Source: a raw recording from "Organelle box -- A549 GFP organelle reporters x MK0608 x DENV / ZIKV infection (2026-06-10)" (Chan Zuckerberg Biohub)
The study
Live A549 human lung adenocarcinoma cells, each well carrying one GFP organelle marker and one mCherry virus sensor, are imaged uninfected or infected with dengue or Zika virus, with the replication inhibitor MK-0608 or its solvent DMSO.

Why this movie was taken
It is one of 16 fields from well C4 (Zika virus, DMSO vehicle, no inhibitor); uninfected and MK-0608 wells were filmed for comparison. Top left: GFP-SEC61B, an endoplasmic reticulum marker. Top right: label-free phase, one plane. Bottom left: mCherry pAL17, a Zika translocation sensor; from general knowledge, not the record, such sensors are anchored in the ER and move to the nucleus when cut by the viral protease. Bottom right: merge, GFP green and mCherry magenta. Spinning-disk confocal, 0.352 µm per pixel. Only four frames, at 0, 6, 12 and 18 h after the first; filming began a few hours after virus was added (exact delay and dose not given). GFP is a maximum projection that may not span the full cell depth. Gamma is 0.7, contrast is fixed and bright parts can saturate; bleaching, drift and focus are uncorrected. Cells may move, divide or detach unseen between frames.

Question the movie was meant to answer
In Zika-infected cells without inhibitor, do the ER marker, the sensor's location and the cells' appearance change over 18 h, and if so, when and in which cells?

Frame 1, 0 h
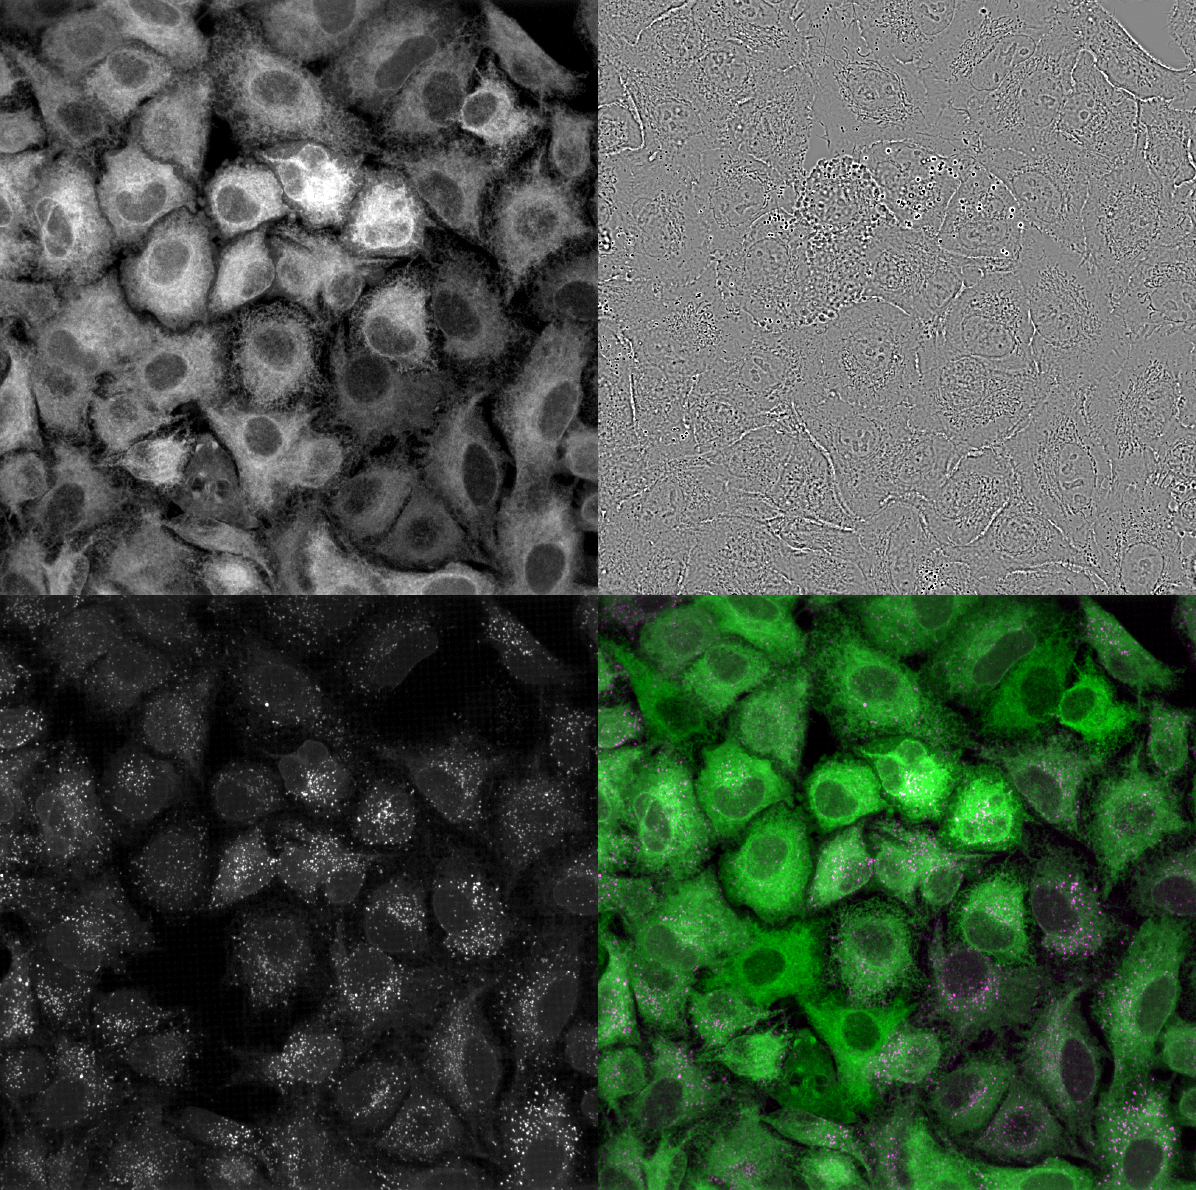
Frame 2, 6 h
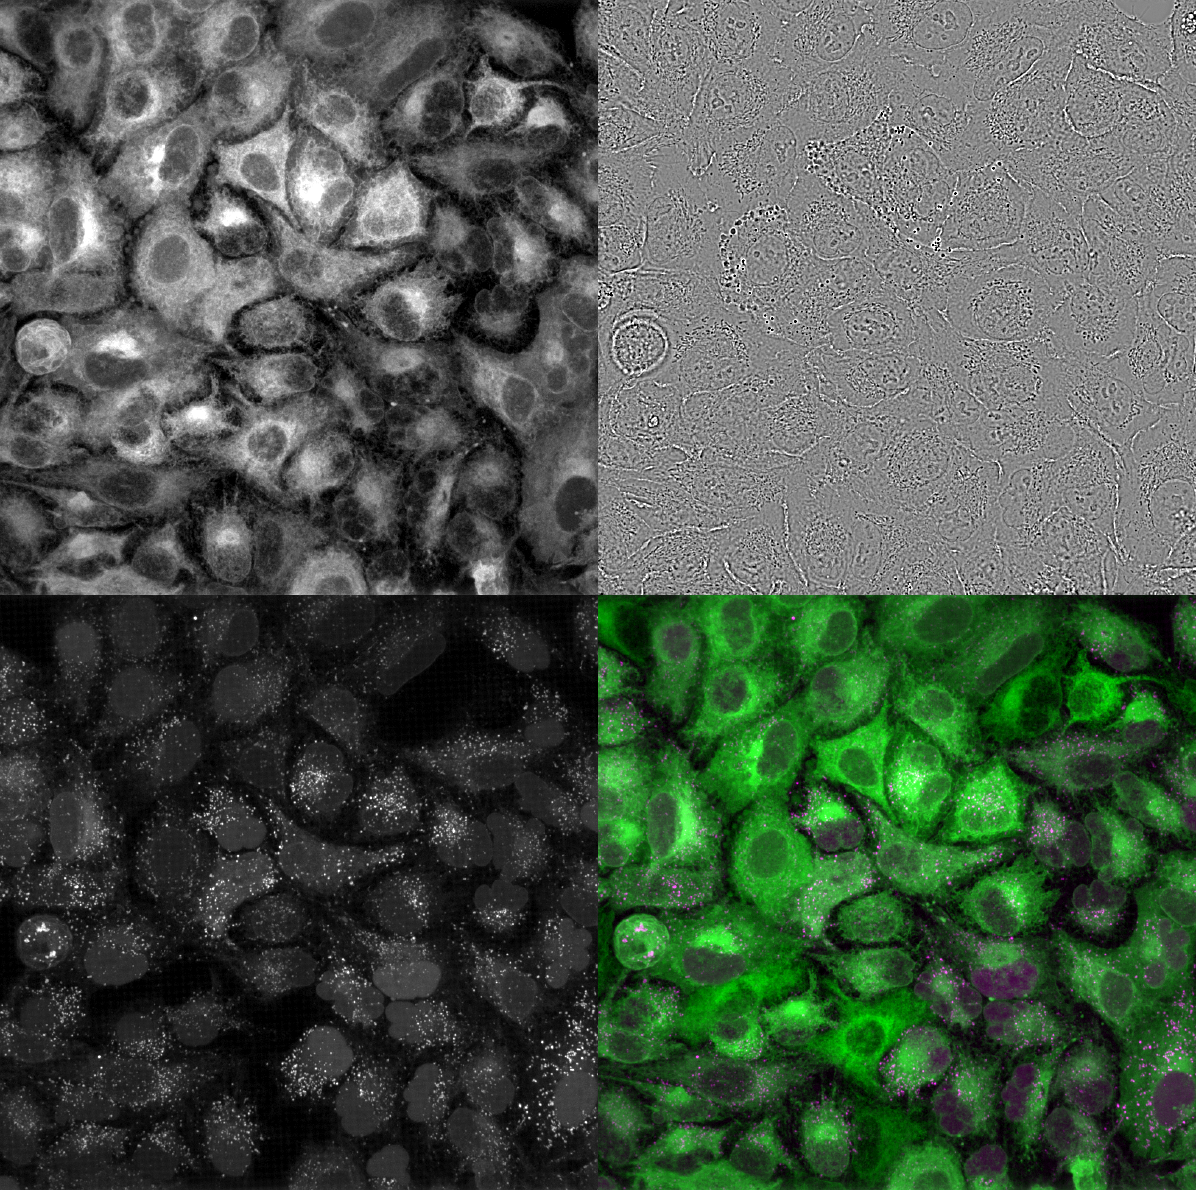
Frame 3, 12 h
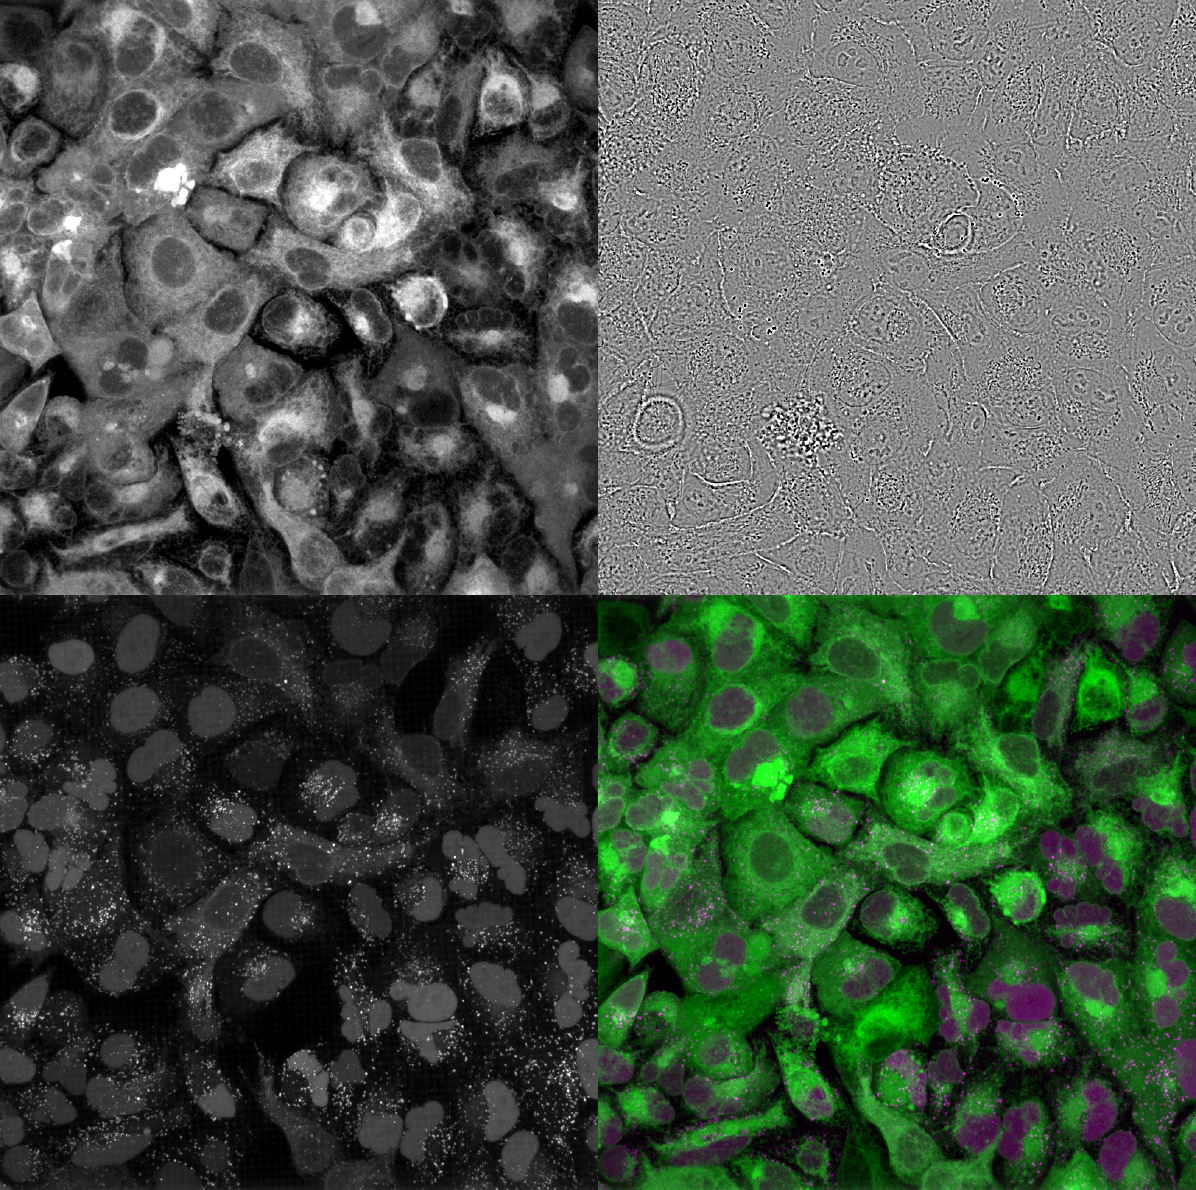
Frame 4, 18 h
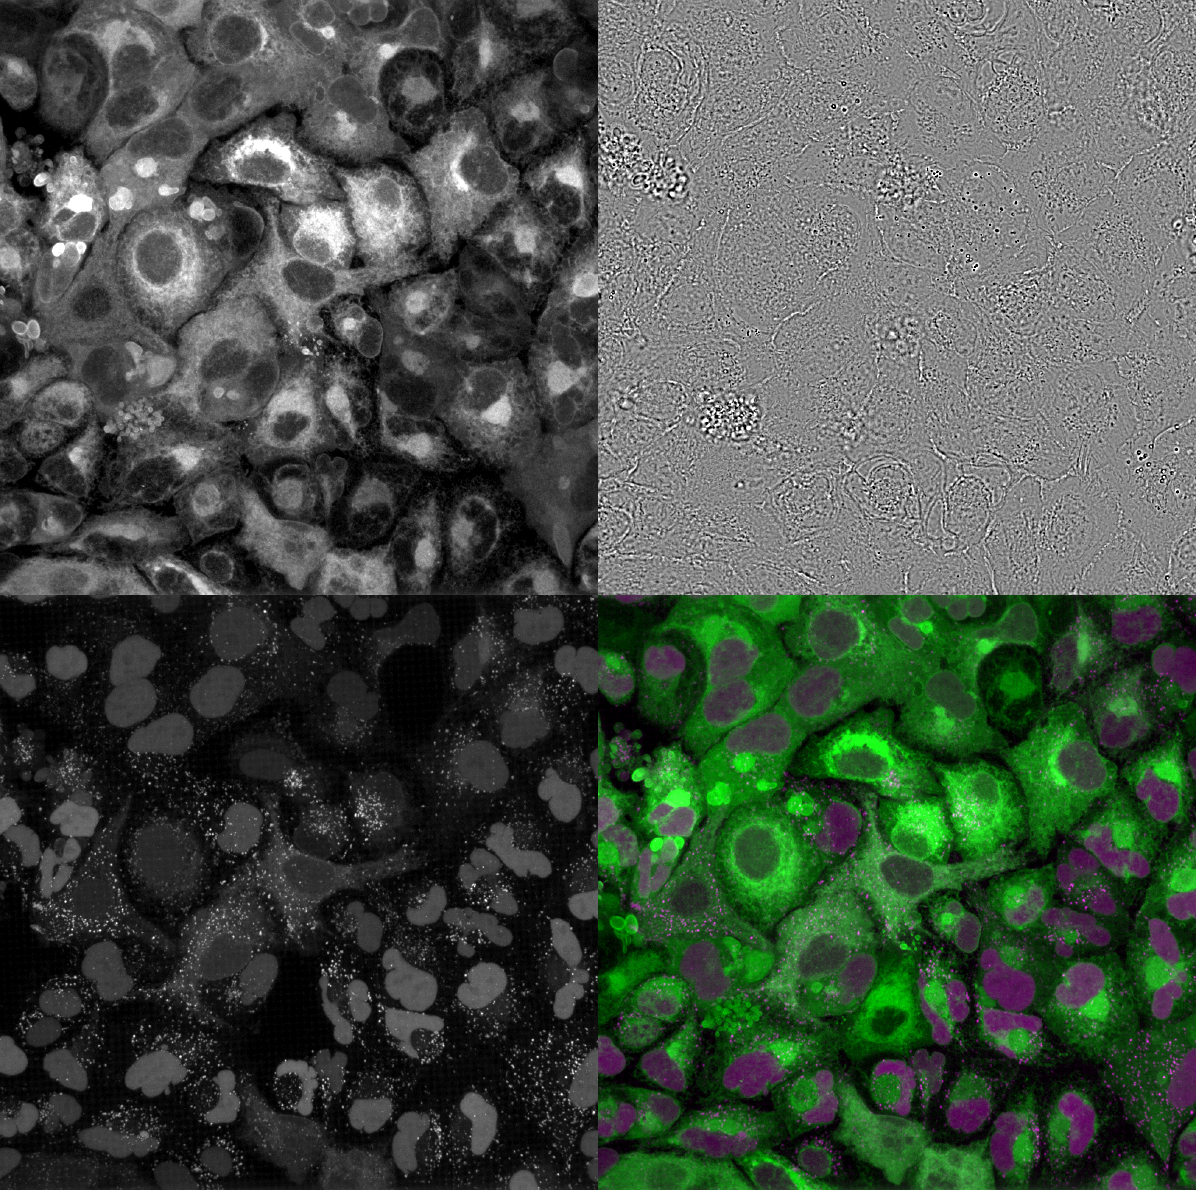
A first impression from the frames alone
SEC61B loses its visible network and becomes an even haze in cells with smooth round SEC61B bodies. Seen: at 12 and 18 h a few broad cells lose the lacy ER texture, and often the sharp nuclear rim, while holding a few smooth, bright SEC61B bodies. Their neighbours keep a reticulum or a juxtanuclear patch. The nuclei stay dark in the SEC61B channel. Inference: if protease or breakdown had freed GFP as a small soluble protein, it should partly enter the nucleus, so the haze is more likely fine vesiculated or sheet-like ER, or a large soluble complex. The cells could be following a different route from juxtanuclear gathering: ER fragments with part of the membrane condensing into bodies. Viral protease is known from other work to cut the ER-phagy receptor FAM134B, which could favour such a change. Loss of focus and a partial-depth projection remain possible, but neighbours in the same plane look sharp.

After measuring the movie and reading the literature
Infected cells' ER net blurs into even haze
In some Zika-infected human lung cells, the lacy membrane network marked by SEC61B gives way, within about 6-12 hours, to an even haze around a few smooth bright lumps, usually after a stage in which the marker had gathered beside the nucleus.

What is seen: at 12 and 18 h several spread cells show even SEC61B signal up to a clean cell edge, with a few smooth bright bodies and mostly dark nuclei, beside neighbours with visible reticulum. Cause and membrane nature are untested; z-stacks, photobleaching, a second marker and electron microscopy were not available.

Dim cells can look smooth through poor signal, so I compared texture with the lowest found anywhere at equal brightness. Of nine haze cells measured, six fell below the lowest reticular cell in the infected wells (1.09 times the floor) and three did not. All four with an earlier value fell: D from 1.49 to 0.66, E from 2.22 to 0.83, C from 1.52 to 1.02, A from 1.73 to 0.82, the last with an uncertain first box. Boxes were hand-placed and unblinded, and some misplaced ones were set aside.

Against the reading, two uninfected cells were just as even (0.59-0.74), one with a dark nucleus, and whole-field texture did not separate conditions. Haze alone is therefore not specific. Haze with smooth bodies appeared in all three untreated Zika fields (roughly 5, 7 and 9 cells by eye, one well), in neither uninfected field, and in about two cells with MK-0608. One well per condition cannot establish inhibitor dependence.

A maximum projection can overlay layers of network and produce some smoothing, and small pixels were lost to downsizing. Against this as the whole cause, sensor puncta in haze cells are compact and SEC61B bodies have sharp borders in the same channel.

The first reader proposed a route separate from juxtanuclear gathering. Five of five haze cells followed back to 6 h held a juxtanuclear patch first. Such patches are common at 6 h, so this weakens the separate route without proving a sequence. Most haze nuclei hold translocated sensor; one C4_11 cell barely does.

Nuclei at 0.18-0.54 of cytoplasm in the main movie disfavour small soluble GFP, but other fields range to 0.86 and reticular cells overlap; a large cytosolic complex is not excluded. Some rimmed discs may be debris, and dying cells remain a compatible reading.

The record has no paper. The nearest one opened shows Zika concentrating ER beside the nucleus and leaving a sparser network (PMC10754076). What is left as new is the even haze with smooth bodies afterwards, not found in the passages read. SEC61B-positive whorls under stress and ER vesiculation in dying tumour cells (abstract) are known, so I class this as a new case of a known kind.

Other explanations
1. Cytosolic or large-complex GFP-SEC61B, about 0.25. For: evenness to a sharp edge; one C4_6 haze cell with N/C 0.86. Against: most haze nuclei dark, versus 0.78-1.00 in one even uninfected cell. A large complex would stay out of nuclei and is not excluded.
2. Projection, partial depth or focus, about 0.15. For: a maximum projection stacks layers of network, 0.352 µm pixels are coarse, no z-stack. Against: compact puncta, sharp GFP body edges, reticular neighbours in the same frame.
3. Ordinary flat or low-expressing cells, about 0.2 for haze alone. For: two uninfected cells at 0.59-0.74, one with a dark nucleus. Against: no smooth bodies there; followed infected cells had more texture earlier.
4. Dying cells losing ER structure, about 0.35, compatible with the main reading. For: dim cells, debris nearby. Against: C and D stay spread for at least 6 h.
5. Bodies as debris or blebs of neighbours, about 0.25 for peripheral rimmed discs, less for juxtanuclear lumps.
6. Bodies as ER whorls or GFP-driven stacks, about 0.3; no ultrastructure.
These overlap and do not sum to one.

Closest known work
Nearest opened: PMC10754076 (passages). Live super-resolution of ZIKV-infected HeLa cells; ER clusters merge into perinuclear main replication compartments, about 50% of ER concentrated, remaining network 'sparser'. Same: gathering and depletion elsewhere. Left as new: the even haze with smooth bodies after gathering, not found in the passages read.
PMC7708840 (opened, passages): Sec61β-GFP in ZIKV-infected U87 cells; dense crescent of central tubular matrix. Same marker and virus; fixed, 48 h; no haze in the passages read.
PMC8026990 (opened, passages): ER stress makes GFP-Sec61β-positive ER whorls and, without PERK, swollen spheres. Similar to the bodies; drug stress, not Zika.
PMC13392929 (opened, passages): review; NS2B3 cleavage of FAM134B by DENV and ZIKV. Supports the cited fact, not the haze.
PMC9640912 (opened, part): ER plus protease-translocation reporter in DENV infection; live-result section not fully read.
PMC11938384 (abstract only): loss of peripheral ER structure and ER vesiculation in dying tumour cells; different trigger.
PMC2668765 and PMC6876568 (abstract only): ER fission or fragmentation under other triggers.

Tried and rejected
Whole-field texture thresholding: no separation between conditions, uninfected if anything smoother; crowded cytoplasm and nuclei are also smooth.
Automatic bright-body count, 0-18 h: Zika C4_1 20, 31, 43, 51; C4_6 11, 15, 41, 45; C4_11 25, 39, 44, 60; MK-0608 22, 8, 15, 22; uninfected 18, 11, 8, 5 and 20, 13, 10, 9. It also counts juxtanuclear patches and debris, so it does not count haze cells' bodies.
Raw, noise-uncorrected texture overlapped heavily between haze and network boxes (0.045-0.220 vs 0.074-0.336) and was replaced by the noise-matched measure.
Misplaced boxes or points in a check (F at 12 and 18 h; other9 18 h haze; other2 12 h 'ret'; E 6 h nucleus) were set aside after seeing the values, which is a bias risk.
Bleaching: field-mean GFP fell in C4_1 (0.223 to 0.198) and C4_11 (0.192 to 0.161), was flat in C4_6 (0.220 to 0.217), steady or rising in controls, so no uniform bleach explains it.

